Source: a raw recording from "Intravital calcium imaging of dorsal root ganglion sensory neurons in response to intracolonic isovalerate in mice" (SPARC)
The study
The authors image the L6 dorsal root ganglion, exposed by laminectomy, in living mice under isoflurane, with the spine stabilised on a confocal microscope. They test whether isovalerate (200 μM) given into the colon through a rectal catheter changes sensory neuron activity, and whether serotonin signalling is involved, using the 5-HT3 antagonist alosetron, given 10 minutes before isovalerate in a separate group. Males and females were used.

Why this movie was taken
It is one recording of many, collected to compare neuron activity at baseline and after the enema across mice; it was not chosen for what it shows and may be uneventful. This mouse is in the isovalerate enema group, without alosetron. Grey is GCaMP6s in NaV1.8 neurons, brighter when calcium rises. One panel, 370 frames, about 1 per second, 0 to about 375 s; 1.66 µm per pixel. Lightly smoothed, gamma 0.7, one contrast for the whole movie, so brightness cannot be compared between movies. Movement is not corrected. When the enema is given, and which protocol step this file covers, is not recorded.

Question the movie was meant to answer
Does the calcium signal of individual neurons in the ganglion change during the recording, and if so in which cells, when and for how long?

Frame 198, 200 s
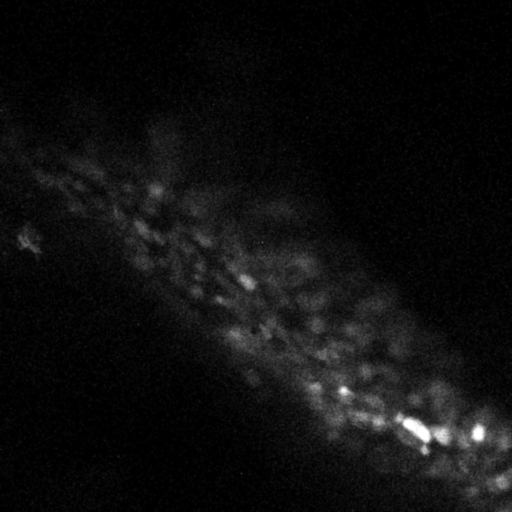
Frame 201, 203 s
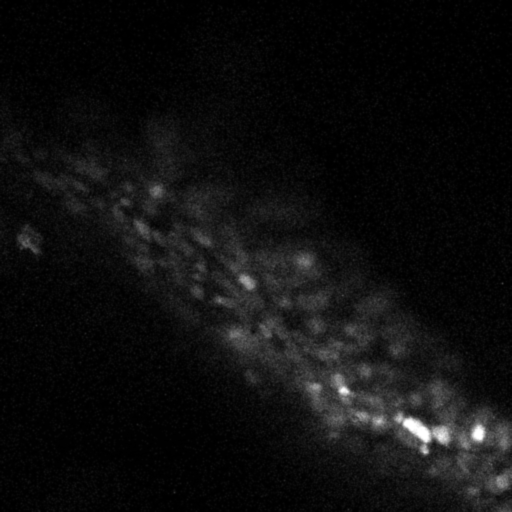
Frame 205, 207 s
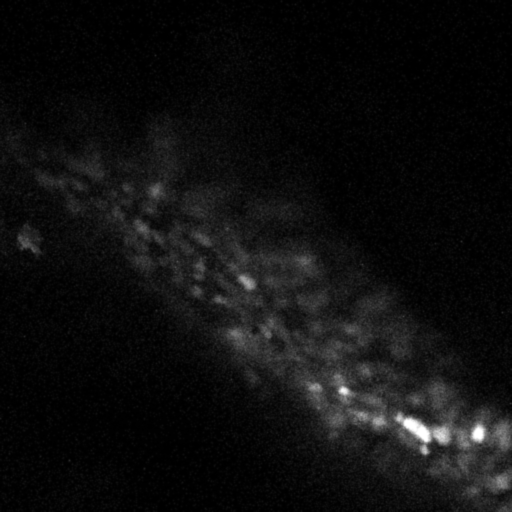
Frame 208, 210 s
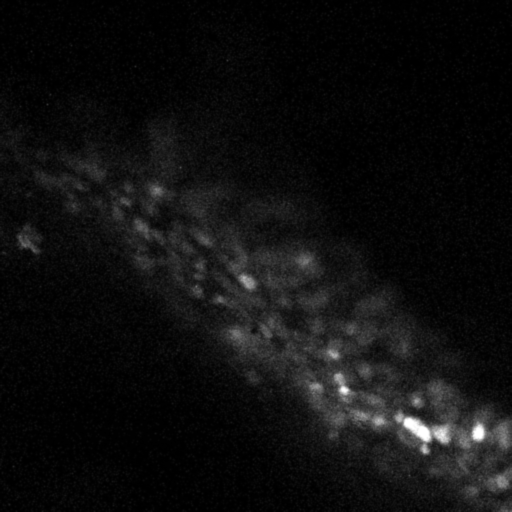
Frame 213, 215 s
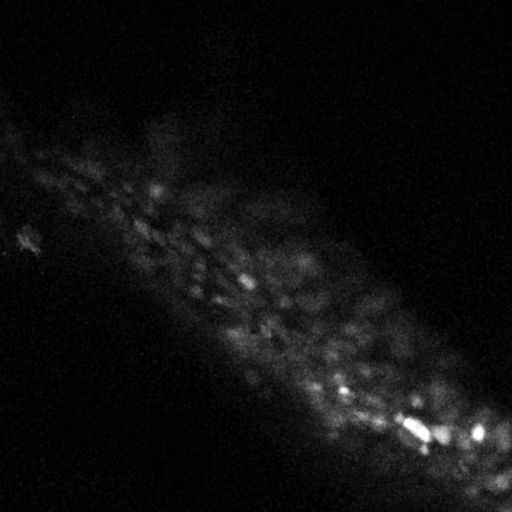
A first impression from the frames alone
One coordinated episode of two volleys about 10 s apart in largely the same scattered neurons. Seen: nine or more separate somata brighten within about 4 s near 200-203 s, mostly decay by 207 s, and largely the same cells rise again near 209-212 s. Silent cells lie between them, and the persistently bright cells change by less than 4%. Per the notes, up to twelve sites rise within about 5 s, against at most nine in a thousand randomly time-shifted versions of the traces. Established: L6 afferents usually fire independently in the absence of a common stimulus. Inference: a recurring shared input, such as a colon or bladder contraction, a body movement or enema handling, recruits a functional subset. Coupling through satellite glia is a weaker alternative. The cause is not visible and isovalerate cannot be assumed.

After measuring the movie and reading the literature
Two nerve-cell volleys bracket a brief tissue shift
In one living mouse, 18 of 53 active nerve cells in a spinal ganglion brightened in one or both of two waves about eight seconds apart, and the ganglion shifted by less than a micrometre during the same seconds, which suggests, but does not prove, that the cells were answering one brief body or handling event.

The cause of this episode cannot be tested here: no enema log, pressure or muscle record, or colon label exists. What follows separates what is seen from that.

Seen. Most active sites in this ganglion fire rarely and alone. Near 200 s that changes. Of 53 active cell-sized sites, twelve begin to brighten within five frames from 198 and ten from 205; at most four coincide elsewhere, and two thousand time-shifted versions reach at most nine. Removing motion-sensitive sites, or using no registration and no background subtraction, leaves the result standing. Moving a static image by the measured displacement fakes at most 6.5% brightening; all 18 participants exceed three times the fake signal even at double displacement. Smoothing, 8-bit scaling and frame choice could not produce it: every frame was used, none are repeated, and neighbouring tissue changes by about 1%. A single plane could merge cells lying close in depth, so 18 is a count of sites.

The first reader's wording needs trimming. The volleys are about 8 s apart, and only 7 of 18 sites pass threshold in both; five join the first alone and six the second alone. Some persistently bright cells dim by 4-11%. The order of firing does not repeat.

The ganglion also moves. All four quarters shift about 0.4 pixel (0.65 um) at frames 196-197 and return by 208. Both volleys fall near these steps, with p between 0.005 and 0.038 over eight settings, in a test chosen after seeing the trace. Against a causal link, two other steps as large or larger recruit only 2 and 3 of 53 sites, steps and firing are otherwise uncorrelated, and the second volley starts slightly before the return.

Inferred, about 70%: one brief event, such as handling, a gut or bladder contraction or a twitch, tugged the ganglion and excited a shared set of afferents. That one gut stimulus can drive scattered L6 cells is known ex vivo (PMC6513768). The nearest opened paper, PMC12140901, describes movement-linked group firing that is clustered and confined to injured nerves; here 18 sites are not clustered (p = 0.28), and no nerve was deliberately injured. What is left as new is one paired, scattered episode in one mouse. Isovalerate cannot be credited: activity is not raised afterwards and the enema time is unknown.

Of five other movies, none repeats the pair. One female shows a larger single volley, 31 of 93 sites, without a shift plateau. The record mentions no such volleys; the paper was not available. The practical message is modest: check for brief shared volleys before counting cells as enema responders.

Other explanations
1. Brightening faked by motion, focus or neuropil. For: a step at each volley. Against: simulated motion gives at most 6.5% dF/F, 18 of 18 exceed three times the doubled value; synchrony survives with and without correction. Under 2%.
2. A shared input unrelated to the movement (the shift being coincidence). For: 2 of 4 large steps have no volley; the female's volley has no shift. Against: p = 0.005-0.038. About 13%; it would keep the shared-input idea but remove the timing clue.
3. Mechanical excitation inside the ganglion, as in Piezo2-dependent clustered firing. For: displacement coincides. Against: the largest step recruits 3 of 53; not clustered; published only after nerve injury, never in shams. Axons injured by the acute surgery cannot be excluded. About 8%.
4. Coupling through satellite glia or ATP. For: onsets spread over seconds. Against: no clustering (p = 0.28), no repeated order. Not directly tested; about 4%.
5. Slow chemical response to isovalerate. For: this mouse is in that group, and three late cells, (258,207), (444,361), (230,283), rise at 214-223. Against: abrupt, about 15 s, event rate 0.21 per frame before and 0.17 after. About 3% as a sole cause.
6. Independent firing by chance: null maxima 8-9 against 12 and 10. Under 1%.

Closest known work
Nearest opened: PMC12140901 (passages read). Adjacent DRG neurons fire together with vessel movement, through Piezo2. Same: sporadic co-activation in vivo at the time of movement. Differs: spatially clustered, only after nerve injury, never in shams.
Left as new: one episode of two volleys in 18 of 53 scattered active sites, without deliberate nerve injury, at the ends of a whole-ganglion shift.
PMC9908980 (passages read): synchronised DRG activity after spared nerve injury, not sham, through ATP. Differs: injury, pairwise correlation, no paired volley.
PMC6513768 (passages read): ex vivo L6 DRG GCaMP6f; colorectal afferents respond to 5 s distension steps or flow, and are described as scattered. Same: one gut stimulus can drive scattered L6 somata. Differs: ex vivo, known stimulus.
PMC11017743 (passages read): spontaneous L4 activity in vivo, warns of movement artefacts. Does not report this in the passages read.
PMC7991386 and PMC6625980 opened; nothing matching in the passages returned.
PMC11024818 (abstract only): satellite glia do not respond in time with neurons in naive mice.
The search for on/off distension afferents could not be run (no searches left), so novelty of an on/off response is not established.

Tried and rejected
Rejected: brightening as motion or focus artefact. Not found: clustering; fixed order; raised activity afterwards; neurons recruited by ganglion movement in general, r = -0.04; the paired pattern in 5 other movies. Not usable: stellate structure as an independent motion reference, too noisy; alosetron comparison, 6 ROIs. Could not be run: match to enema log, pressure or muscle records, colon labelling, and a literature search on onset/offset afferents. Raw .czi or .tif not available; all tests use 8-bit, lightly smoothed, single-plane frames.

